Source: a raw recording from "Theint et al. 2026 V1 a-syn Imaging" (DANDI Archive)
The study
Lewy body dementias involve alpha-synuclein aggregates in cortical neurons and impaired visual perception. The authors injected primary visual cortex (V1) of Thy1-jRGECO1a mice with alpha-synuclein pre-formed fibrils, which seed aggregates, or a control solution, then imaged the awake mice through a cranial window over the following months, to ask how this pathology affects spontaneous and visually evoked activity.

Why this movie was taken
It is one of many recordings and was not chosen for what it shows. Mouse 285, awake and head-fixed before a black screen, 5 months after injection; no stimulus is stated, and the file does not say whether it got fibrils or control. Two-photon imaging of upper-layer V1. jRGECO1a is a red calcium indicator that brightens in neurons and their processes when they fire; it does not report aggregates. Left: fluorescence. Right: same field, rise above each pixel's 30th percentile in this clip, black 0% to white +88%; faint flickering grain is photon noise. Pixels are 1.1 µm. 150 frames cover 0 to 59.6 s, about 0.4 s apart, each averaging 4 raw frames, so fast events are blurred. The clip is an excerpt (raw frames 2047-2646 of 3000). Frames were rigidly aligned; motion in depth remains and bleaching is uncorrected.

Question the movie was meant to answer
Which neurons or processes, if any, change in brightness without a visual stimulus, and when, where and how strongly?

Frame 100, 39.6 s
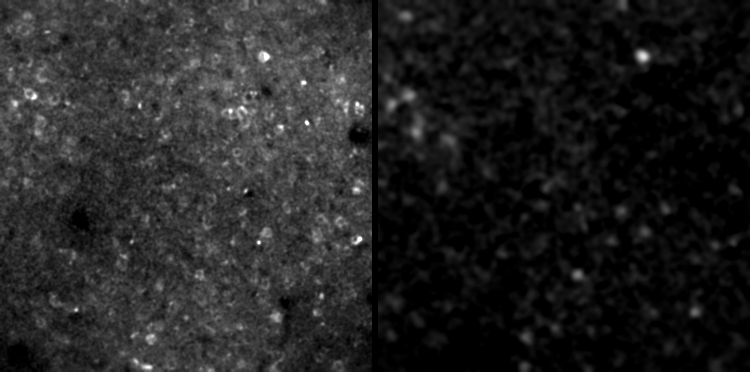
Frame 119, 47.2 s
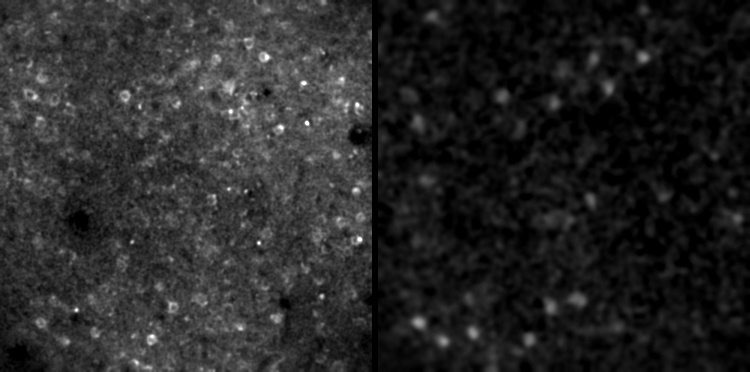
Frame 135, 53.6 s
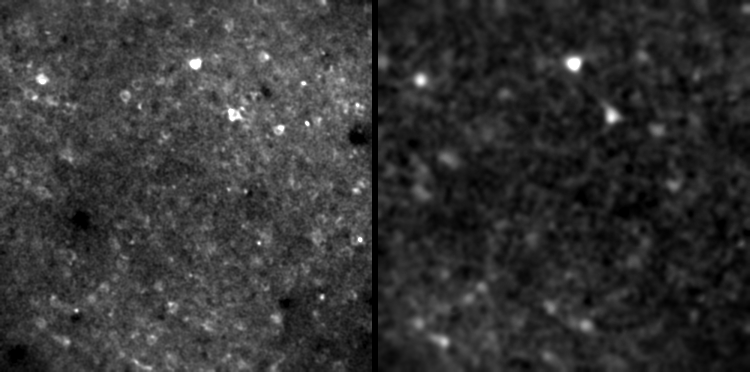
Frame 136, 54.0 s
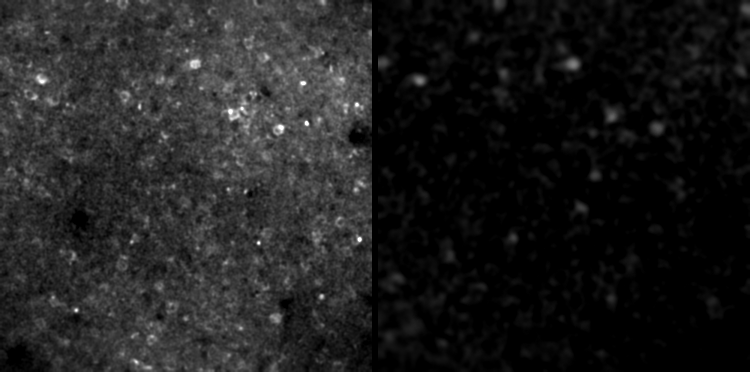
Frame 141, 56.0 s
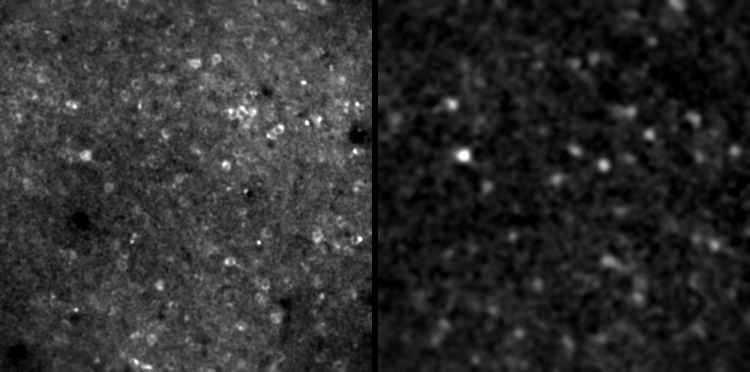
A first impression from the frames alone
A branched process and the haze around it light up twice, with no bright soma attached. Frames: a curved, branching process with diffuse haze below it brightens at 47.6 s and again, more strongly, at 49.2 s. It is gone by 50.4 s and no soma touching it is bright. Established: Thy1 lines also label layer 5 cells, whose apical tufts reach the upper layers, and dendrites can have large calcium events. Inference: this could be a tuft or oblique dendrite of an out-of-plane neuron, carrying back-propagated spikes or a local dendritic event. It could also be an axon arbor. It deserves its own ROI because soma-based analysis would miss it.

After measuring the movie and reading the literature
A thin nerve-cell branch flickers repeatedly on its own
In one awake mouse, a single curved nerve-cell branch in visual cortex brightened in 7 of 150 frames with no visible cell body following it, most simply because it is a dendrite of a neuron whose body lies outside the imaged plane, though the branch was not traced to any cell.

What could not be tested comes first: with no z-stack and no full-rate data, the process was not traced to a cell, and the cause of its calcium signal is unknown.

Pyramidal neurons spread dendrites far from their bodies, so one two-photon plane through upper cortex cuts dendrites whose somata lie elsewhere. In Thy1-jRGECO1a mice neocortical expression is typically higher in layer 5 than layer 2/3, so active processes without a visible soma are expected.

The reported process is real. A curved ridge about 45 px (50 µm) long lights at 47.6 s and more strongly at 49.2 s, 20% and 42% above its median, 5.9 and 9.0 robust SD over its flanks. Residual motion is about 0.2 px and the ridge is not raised at baseline. Averaging four raw frames blurs timing, and smoothing blurs width, but neither would draw the same curve.

Three details change. It is not a pair: the ridge lights in 7 of 150 frames, and a template from the two reported frames matches in place in 5 of 5 others, though those were chosen for brightness. The count itself is unremarkable, since 5% of displaced masks reach it. The haze lies below the ridge in the first reported event and above it in the second, when the whole field was bright. The second branch at 49.2 s is weak and overlaps a ring-shaped soma that also lights alone.

No visible soma follows the ridge. A bright cell at the right edge throws processes over it at 29.6 s, but is near baseline in 5 of 7 events and often fires without it; the overlap is chance level (p = 0.29). A faint patch 30-40 px away covaries with it, active in 4 of 7 events but silent at 47.6 s; it may be another piece of the same cell, or a dim soma. Two distant spots were active in 5 of 7 events and remain unexplained.

The best reading, about 70%, is a dendrite of an out-of-plane neuron. Back-propagated and local events cannot be separated. The nearest paper opened reports tuft transients in awake V1 that are mostly global and shared with the soma, so nothing here is new in kind.

Soma-free processes are clear by eye in 2 of 5 other movies, marginal in 2. The same process could not be looked for elsewhere. Treatment is unknown, so nothing bears on alpha-synuclein, and the source paper was not readable.

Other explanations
1. Dendrite of the in-plane soma at (361,110) (about 9%). For: at frame 75 its processes reach over the ridge, and it is on at 94. Against: near baseline (-0.05 to 0.08) in 5 of 7 events; strongly on at 76 and 95 with a weak ridge (0.06, 0.01); overlap 2 of 7, p = 0.29.
2. Dendrite of the soma at (338,97) or of the dim patch at (285,75), either being an in-plane parent (about 10%). For: (338,97) is raised at 75, 109 and 124; the patch correlates. Against: both dark at 120 (-0.08; about 0.02 or less); (338,97) is on without the ridge at 10, 74 and 144 (r 0.33).
3. Axon arbor (about 5%). Against: width.
4. Several different processes crossing one place, read as one (about 5%). For: haze and side arms differ between events, and frame 75. Against: template match in 5 of 5 other event frames.
5. Motion, focus or registration artefact (about 1%). Against: checks.
A local dendritic spike with a silent soma is a mechanism within the main explanation (about 4%); lack of an in-plane soma says nothing about the soma's firing.

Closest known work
Nearest opened: PMC6974354 (Francioni et al. 2019; opened, passages). Awake mouse V1 layer 5 neurons: apical tuft transients are widespread and highly correlated between sibling branches (r = 0.92), also in darkness; branch-specific events are rare and small; almost all tuft events are also seen in the soma. Same: V1, awake, process-level transients without a stimulus. Differs: GCaMP6, identified neurons, soma/trunk/tuft imaged. What is left as new: nothing in kind; only an untraced example in this dataset.
PMC6181368 (Thy1-jRGECO1a mice; opened, passages): neocortical expression typically higher in layer 5 than 2/3, which makes deep-cell dendrites in an upper plane plausible. Differs: somatic analysis.
PMC8643497 (opened, passages): awake two-photon imaging after fibril seeding, manual regions of interest; the passages returned report no dendritic calcium activity.
PMC12121936 (opening only): toolbox for subcellular ROI detection and grouping.
PMC5686812 (opening only): dendritic calcium abnormality in an Alzheimer model; a lead only.

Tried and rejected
Motion, focus, registration: rejected. Visible somata at (361,110), (338,97), (341,80), (323,58) as parents: no reliable coupling, not strictly excluded. Field-wide neuropil surge as sole cause: rejected for the ridge (r with global brightness 0.11), likely contributes to the haze at 124. Event count as evidence: dropped, 5% of displaced masks match it. Distant spots (40,120), (155,115): 5 of 7 events each, a level found somewhere in 4 of 1,000 random 7-frame sets, about 160-290 px away, not followed up. Field matching to the mouse's other two movies failed. My earlier '4 of 5 movies' included soma-attached events and was narrowed after a stricter filter.
Processing: averaging 4 raw frames and spatial smoothing blur timing and width, so onset order and fine branching are untrustworthy. The 30th-percentile baseline can rescale but not create a curve; I recomputed dF/F from the left panel and found it there, and the curve is faintly visible in raw fluorescence at 124. The excerpt covers 600 of 3,000 raw frames, so the event rate may not be typical.

